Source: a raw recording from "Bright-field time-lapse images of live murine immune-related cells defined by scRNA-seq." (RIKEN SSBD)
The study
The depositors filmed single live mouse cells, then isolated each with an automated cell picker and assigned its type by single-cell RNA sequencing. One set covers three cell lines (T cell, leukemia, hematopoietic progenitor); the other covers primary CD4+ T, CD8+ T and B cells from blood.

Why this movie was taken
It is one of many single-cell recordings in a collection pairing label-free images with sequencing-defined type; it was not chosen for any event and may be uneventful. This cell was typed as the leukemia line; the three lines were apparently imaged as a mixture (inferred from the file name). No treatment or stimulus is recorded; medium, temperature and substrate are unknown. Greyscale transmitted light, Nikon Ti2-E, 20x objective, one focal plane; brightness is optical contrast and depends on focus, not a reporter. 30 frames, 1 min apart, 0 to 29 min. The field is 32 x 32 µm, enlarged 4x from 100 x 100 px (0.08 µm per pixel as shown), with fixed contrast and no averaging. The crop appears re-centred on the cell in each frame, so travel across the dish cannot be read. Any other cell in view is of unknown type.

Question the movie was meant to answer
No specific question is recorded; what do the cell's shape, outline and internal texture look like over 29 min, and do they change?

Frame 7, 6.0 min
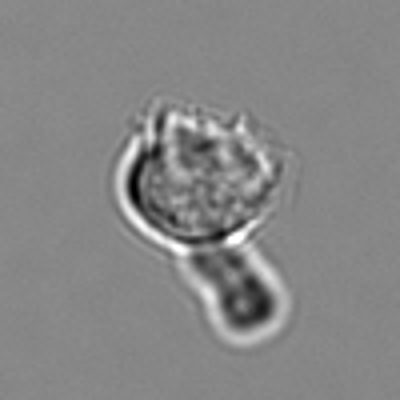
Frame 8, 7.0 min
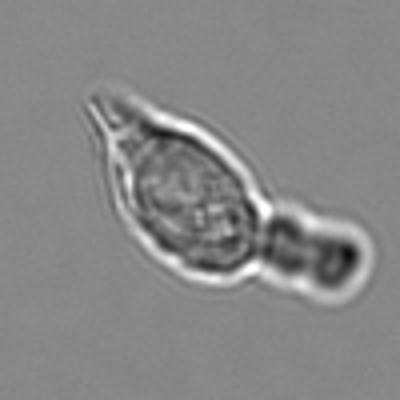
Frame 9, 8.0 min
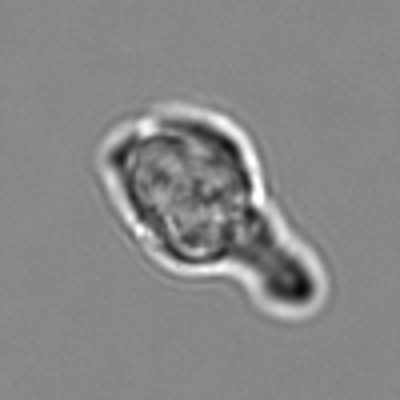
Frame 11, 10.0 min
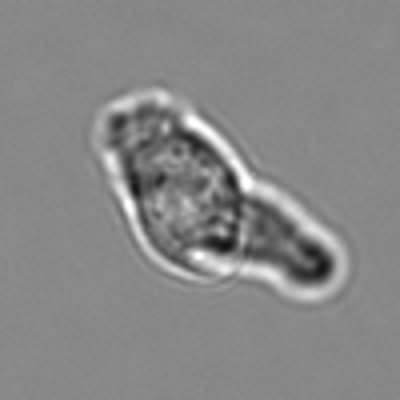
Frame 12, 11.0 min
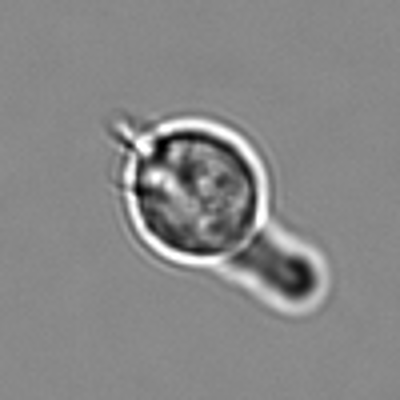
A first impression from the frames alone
Rounding coincides with continued or fast travel instead of a pause. Frames: the body is a near-circle with a smooth rim or inward folds at 8, 11, 19 and 24 min. Alignment to the faint background gives advances of about 10, 6, 16 and 19 µm in the minutes ending there. At 29 min a similar round shape comes with almost no travel, so roundness alone does not set speed. Established: confined or weakly adherent amoeboid cells can move by cortical flow with little visible protrusion. Inference: the runs may be bursts of rear or cortical contraction that gather the surface and throw the body forward. One-minute sampling could hide a protrusion that formed and was overrun, and fluid drift is not excluded.

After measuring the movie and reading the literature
Leukemia cell's roundness does not track its speed
In this one leukemia cell, filmed once a minute, a rounded outline followed long steps about as often as short ones, so roundness at that sampling marked neither a pause nor a clear burst of movement.

What cannot be tested comes first. One frame a minute, with no label for myosin, flow or adhesion, cannot show whether contraction propels this cell; no tracer in this movie rules out drift; and one cell with 29 steps can exclude only fairly strong links between shape and speed.

The cell is a pear-shaped leukemia cell with a persistent knobbed tail. The first reader saw it round after several long steps and proposed contractile bursts. The crop follows the cell, but the faint background can be registered: residual 0.22 px, 2 of 600 unrelated pairs pass, and 11 of 13 held-out pairs agree. Cropping and re-centring therefore do not create the steps; enlargement adds no information. A single focal plane and a 2D outline could make a tilted or raised cell look round, and this is not tested.

The quoted steps are about right: 9.8, 6.5, 16.4 and 18.3 um ending at 8, 11, 19 and 24 min, and 1.0 um at 29 min. Rounding is thus not simply a pause. But it does not mark fast travel either. Six of 13 round frames follow an above-median step, against 8 of 16 elongated ones; the rank correlation is 0.06 (-0.33 to 0.44). Of seven rounding events, four follow above-median steps, one marginally, and three follow 1.0, 2.4 and 4.6 um. The reader's four minutes reach p = 0.048 only because they were picked after the fact. None of three usable movies shows speed rising with roundness; one, poorly outlined, shows the reverse.

The four claimed steps are mainly whole-cell translation, with the new tail about where the old body or front had been. The rear gained 1.2-2.3 um on the front in three of four, a small sign in favour of contraction. Motion followed the tail-to-body axis in 22 of 29 steps; two real backward steps and a swing about the tail tip at 22-23 min suggest a weakly attached body held at its rear (inference). Frames just before the rounding show a spike, lobe, lamella or ruffle.

Drift is unlikely: a round T cell moves at most 1 um/min and debris stays nearly fixed, but these are other movies.

The record holds no paper or motility analysis. The nearest work opened, on T cells in collagen, has the same round body, tail and speeds of 7-20 um/min; rounding-driven propulsion is described in fly fat body cells. What remains new is a null result in one cell. Ordinary fast amoeboid crawling, undersampled in time, is the best-supported reading.

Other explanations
1. Contraction bursts throw the body forward during rounding (about 8%). For: 4 of 7 rounding events follow above-median steps, including 18.3 and 22.4 um; slight rear catch-up in 3 of 4 claimed steps; 3 of 4 events in other6. Against: steps of 1.0, 2.4 and 4.6 um at the other three events, no correlation, catch-up of no more than 2.3 um. Myosin and flow untested.
2. Rounding marks a pause (about 6% in this movie). For: 2, 20 and 29 min, and other4. Against: 16-18 um steps into round frames at 19 and 24 min.
3. Fluid drift or stage error makes the long steps (about 5%). Not testable within this movie. For: a tethered cell in flow would also align its axis; the body swings about a nearly fixed tail tip at 22->23 min. Against: direction changes with the cell's axis and the tail relocates by a body length. In other movies, a round T cell moves at most 1 um/min and debris stays almost fixed to the registered background.
4. Registration artefact (about 1%), except that the single 4->5 min step is less certain.

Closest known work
Nearest: PMC2276041 (opened, passages): T cells in 3D collagen, round main body plus uropod, mean step about 7 um/min, peaks 20 um/min. Same body plan and speeds; differs in cell type and matrix, and no roundness-speed test in the passages read. What is left as new is only a null result in one cell of another line.
PMC9763939 (opened, passages): human B-leukemia lines under agarose, polarized with uropods and migrating; confined, no minute-by-minute rounding in the passages read.
PMC4328143 (opened, passages): contractility-driven stable-bleb migration, about 17 um/min in confinement, invariant pear shape, fails on adhesive 2D. The mechanism the first reader invoked; our cell's shape varies and flow is unmeasured.
PMC12148041 (opened, passages): actomyosin waves cause elongation or rounding and drive swimming of fly fat body cells. Closest to 'rounding propels'; different cell and setting.
PMC5747518 (opened, passages): spontaneous T cell pauses with calcium signals; rounding mentioned for antigen-bound cells.
PMC2864235 (abstract only): alternating expansion and retraction in amoeboid motility.

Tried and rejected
Whole-cell and first-pass body shape included the tail in many frames; replaced by a body mask scaled to the inscribed circle. Neither gives a correlation. Step before, step after and change in shape: none significant in the main movie. Ten-roundest comparison: p = 0.63; for other4 it included one unsupported step (44.4 um) and is replaced by a check, which drops it. Stricter overlap left 4->5 min unresolved. The edge check in a check used an eroded outline and cannot show clipping. The debris search was mostly noise and truncated; only the early other2 particle and the other5 particle (creep 0.6-0.8 um in 29 min) are used. The high-gain view saturated. Earlier wording of 12 of 13 held-out pairs was wrong; it is 11 of 13.

